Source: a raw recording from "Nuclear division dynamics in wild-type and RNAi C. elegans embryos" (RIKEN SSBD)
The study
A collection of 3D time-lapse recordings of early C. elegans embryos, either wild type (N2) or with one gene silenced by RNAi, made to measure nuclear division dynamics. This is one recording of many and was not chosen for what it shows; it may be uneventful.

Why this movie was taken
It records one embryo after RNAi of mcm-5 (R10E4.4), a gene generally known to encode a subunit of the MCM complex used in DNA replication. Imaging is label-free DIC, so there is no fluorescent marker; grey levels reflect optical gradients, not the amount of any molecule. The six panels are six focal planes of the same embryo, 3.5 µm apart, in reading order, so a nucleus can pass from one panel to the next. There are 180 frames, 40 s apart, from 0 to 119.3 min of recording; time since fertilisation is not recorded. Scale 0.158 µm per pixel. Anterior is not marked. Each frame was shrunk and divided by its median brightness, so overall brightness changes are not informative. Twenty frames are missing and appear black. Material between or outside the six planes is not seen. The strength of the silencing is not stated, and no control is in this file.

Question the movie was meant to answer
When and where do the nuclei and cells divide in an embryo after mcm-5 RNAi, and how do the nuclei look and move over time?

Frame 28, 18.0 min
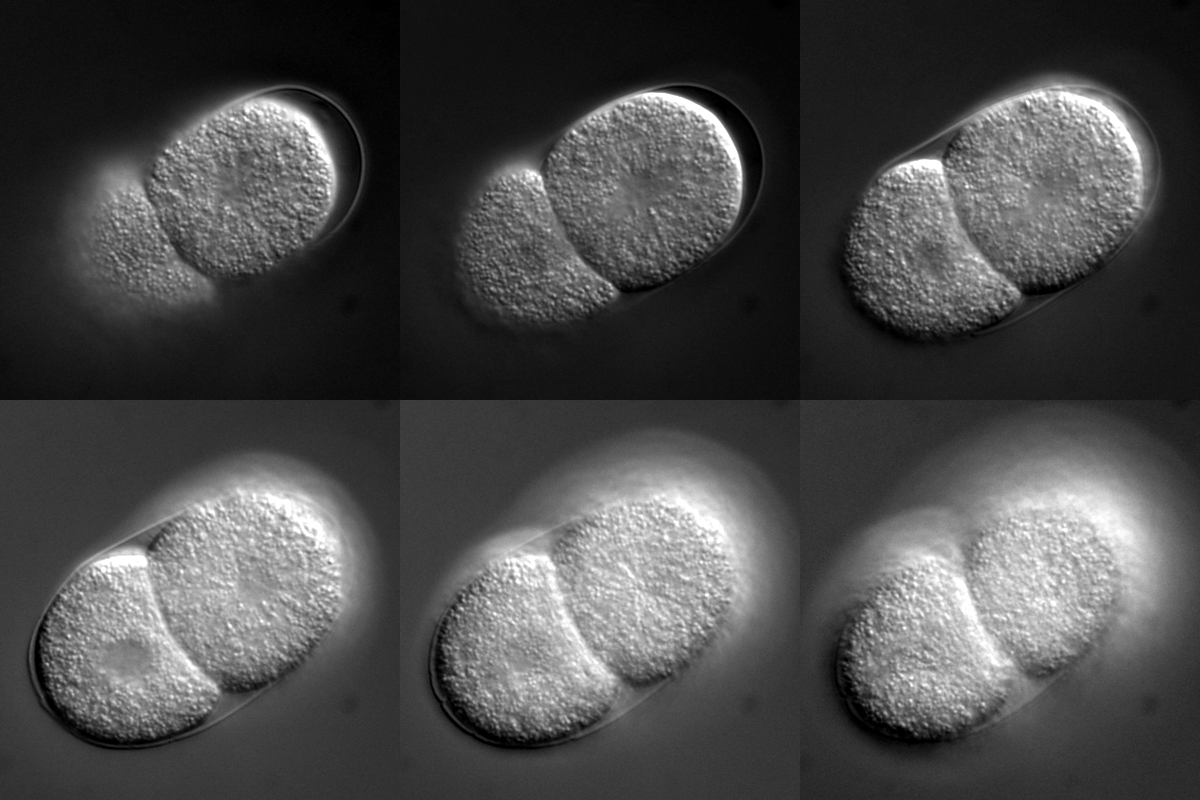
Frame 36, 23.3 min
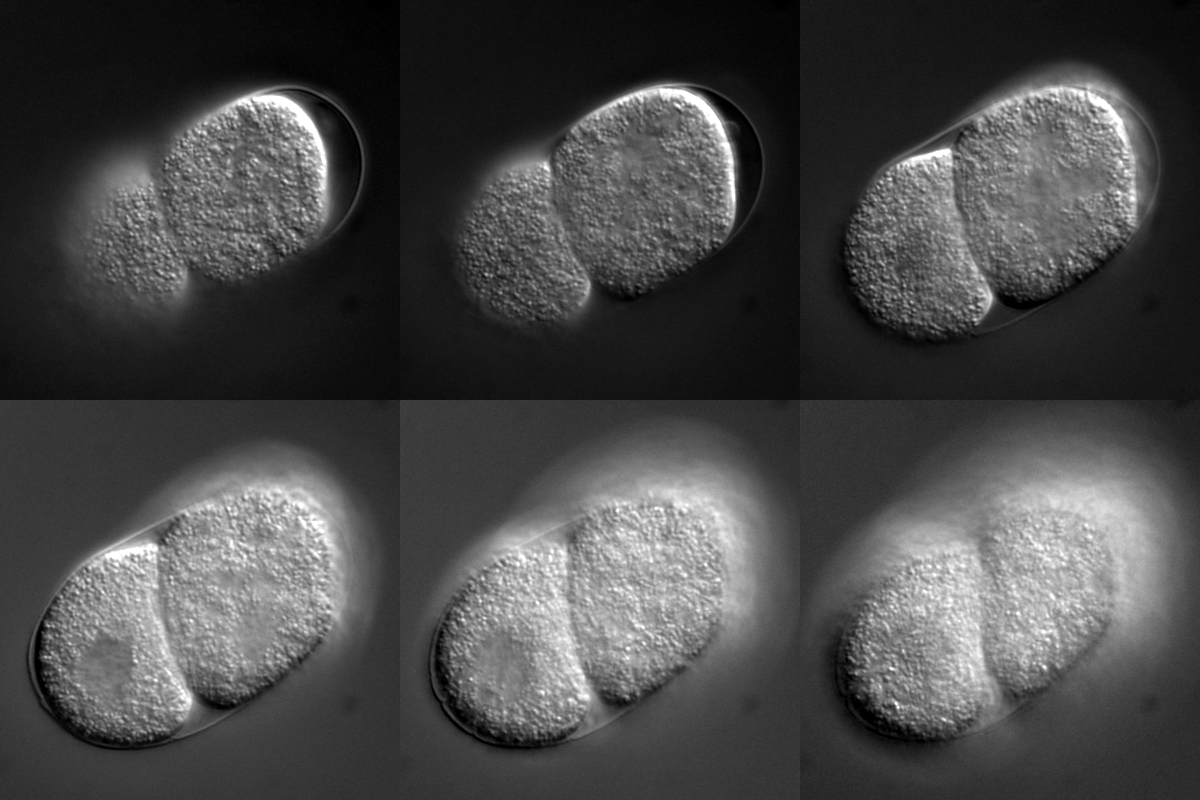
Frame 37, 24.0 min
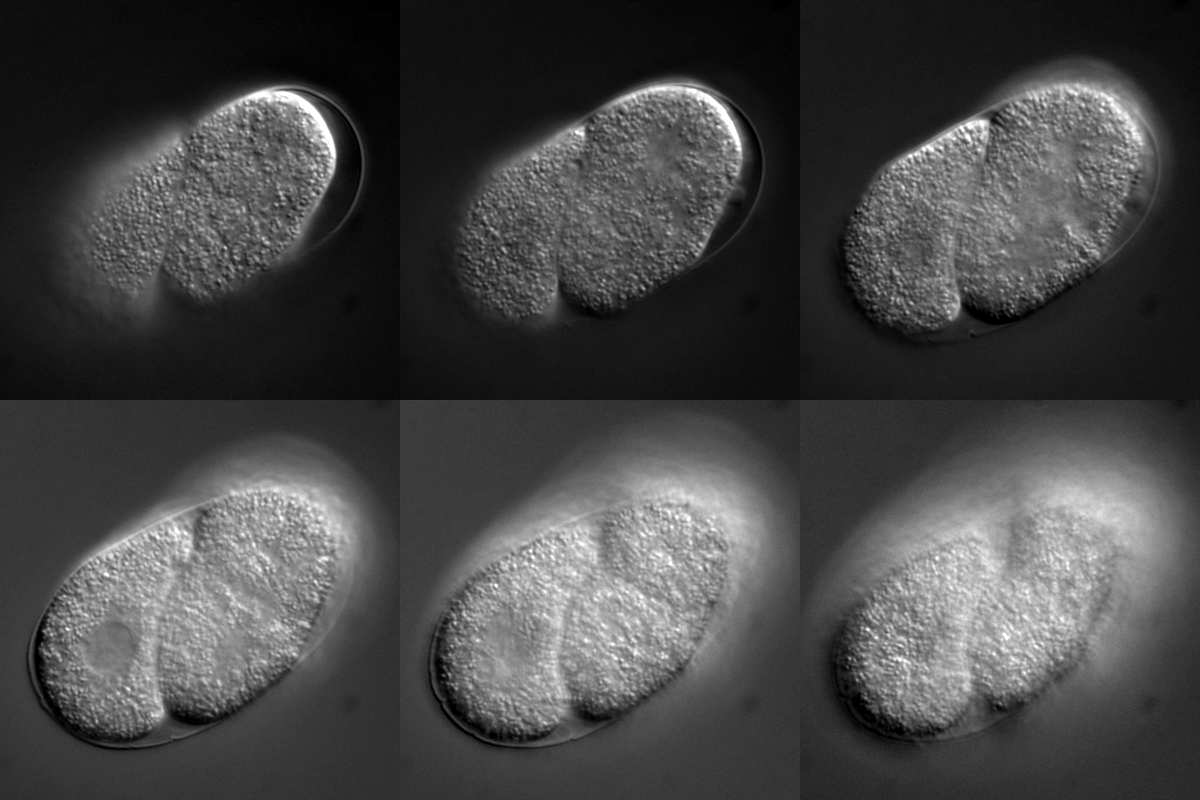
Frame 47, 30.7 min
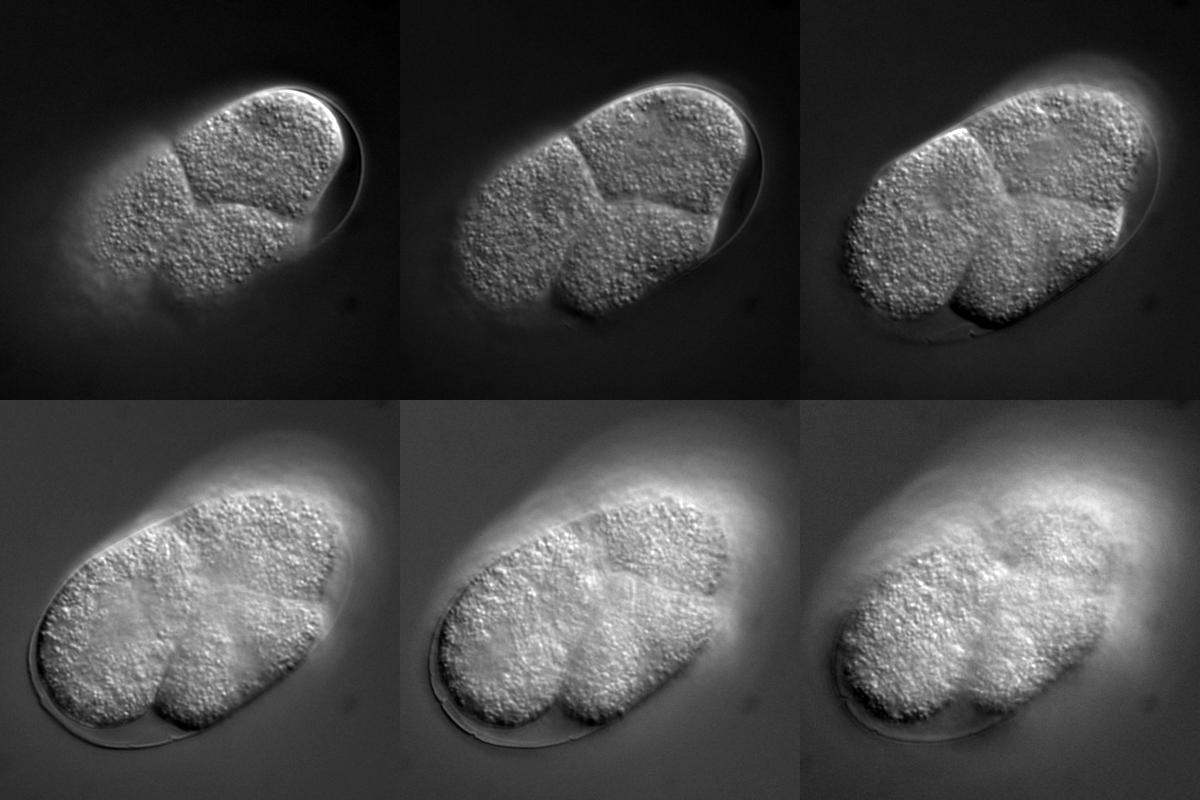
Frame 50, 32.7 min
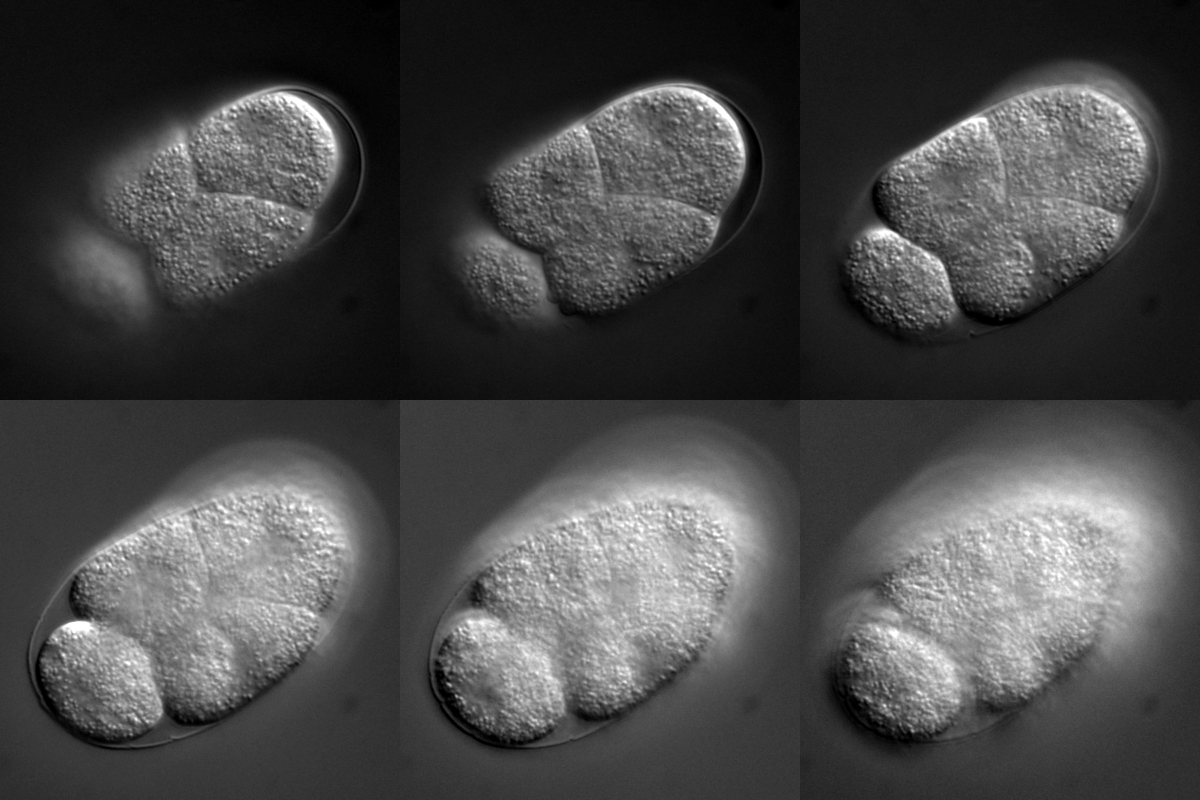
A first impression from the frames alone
P1 rebuilds a clear nucleus and divides late, while AB shows no clear nucleus and divides nearly on time. Frames: after first cleavage P1 gains a round granule-free nucleus that lasts until about 27.3 min. AB shows only a small region beside the boundary near 13.3 min and then hazy areas, yet it divides about 8 min before P1. Established (as cited in the notes): replication stress delays P1 more than AB through an ATR-dependent checkpoint. Inference: fate-dependent checkpoint strength may not be the whole explanation. If under-replicated chromatin was shared unequally, P1 could hold most of the DNA and therefore most of the checkpoint signal, while AB, nearly anucleate, runs on its cytoplasmic clock. The lag would then partly report DNA inheritance.

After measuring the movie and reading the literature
Replication-gene knockdown delays posterior cell; anterior nucleus indistinct
In two of two worm embryos with a DNA-copying gene silenced, the back cell of the two-cell stage divides 7-8 minutes after the front cell instead of 2-3 minutes, and the front cell's nucleus is hard to see; whether the back cell got more DNA cannot be told from these images.

The test that would decide the proposal, DNA in AB and P1 against lag with and without the checkpoint, cannot be run: there is no DNA marker and no checkpoint knockdown. The cause is untested.

What is seen is timing. In 2 of 2 mcm-5 RNAi embryos P1 furrows 7.3 and 8.0 min after AB; in 4 of 4 wild types the lag is 2.0-2.7 min. From the first furrow, P1 takes 33 and 35 frames against 22-25 in wild type; AB takes 22 and 23 against 19-22. So P1 is late and AB nearly on time. Readings were by eye, unblinded, to about one frame; missing frames and plane spacing cannot produce an excess of 7-9 frames.

The nuclear half is partly right. P1 has a round granule-free nucleus until about frame 42. AB shows a patch against the boundary at frames 19-23, mirrored in P1, and a hazy central patch at 28-31 that may be nucleus or aster. Texture at matched age is less clear in AB than in P1 in 2 of 2 RNAi embryos (0.31 vs 0.21; 0.25 vs 0.21), and both cells are less clear than in all wild types (AB 0.14-0.16, P1 0.14-0.19). The measure takes single planes 3.5 um apart and is scaled to each cell, so frame brightness cancels, but focus and asters could produce part of AB's deficit; wild-type AB nuclei are found with the same spacing.

Smooth area points both ways: AB 47, P1 36 um2 in the main movie; AB 59, P1 82 in the replicate. The first goes against P1 holding more, the second for it, and asters confound both. Main P1 grows mostly after frame 39, when AB divides, but replicate P1 is large earlier, so a longer interphase is not a full answer.

The best explanation comes from print. P1 is delayed more than AB under replication stress (PMC5058509); for div-1 the delay is suppressed by atl-1/chk-1 RNAi (PMC2660272); MCM-7 loss gives bridges, with strongest checkpoint at intermediate dose and little at full dose (PMC4521082). The dose here is unknown. That the boundary patches are bridged chromatin is inference.

Unequal DNA as a contributor is not excluded by two embryos. PMC5058509 already says it is unknown whether the AB-P1 difference is developmental or inherited from first-cycle problems. What is left as new is an mcm-5 example. The record reports no result, and the dataset's own paper was not found.

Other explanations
1. Unequal DNA inheritance sets the lag (first reader). Needed test, DNA in AB and P1 against lag: cannot be run in DIC. For: AB texture less clear than P1 in 2 of 2 RNAi embryos; replicate P1 smooth area larger than AB's (82 vs 59 um2); a check. Against: main area goes the other way (36 vs 47); mirrored AB patch in the main movie; the replicate has the weaker clarity contrast but a lag one frame longer, within reading error and n = 2, so this hardly discriminates; the response is strongest in the P lineage at each division under UV. About 0.1 as main contributor, 0.2 as any contributor.
2. Clarity follows interphase length (effect, not cause). For: main P1 area rises mainly after f39, when AB is dividing. Against: AB is less clear at matched age; replicate P1 is already large then (82 um2). About 0.35 as part of the clarity difference.
3. Aster overlap or focus hides AB's nucleus. For: planes 3.5 um apart, large aster zones in AB. Against: AB nucleus found in 4 of 4 wild types with the same spacing. About 0.3 as part of the clarity difference.
4. Intrinsic asynchrony (established knowledge) accounts for the wild-type 2.0-2.7 min only; about 0.05 for the excess.

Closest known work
Nearest: PMC5058509 (opened passages). Same: P1 more delayed than AB under replication stress, timed in DIC from cortical ingression; it says it is unknown whether this is developmental or due to first-cycle problems differentially inherited, and finds the strongest response in the P lineage. Differs: HU/UV, ends at envelope breakdown, no DNA ratio in passages read.
PMC4521082 (opened passages). Same: MCM depletion, bridges, cut phenotype, graded checkpoint. Differs: mcm-7, fluorescent chromatin, first cycle; no AB/P1 comparison in passages read.
PMC2660272 (opened passages). Same: posterior daughter particularly delayed on depletion of replication factors, ATL-1/CHK-1 dependent. Differs: div-1, clk-2.
Not opened: Brauchle 2003, Encalada 2000; PMC4033775 not in the open collection.
Left as new: only the mcm-5 example and the AB clarity figures in two embryos; no new mechanism.

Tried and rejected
Smooth-patch area as nuclear size: rejected as decisive, since asters and spindles score and the two RNAi embryos disagree. DIC contrast as DNA content: not attempted, DIC does not report DNA. No automated or blinded furrow timing. The AB patch was not tracked from boundary to centre.

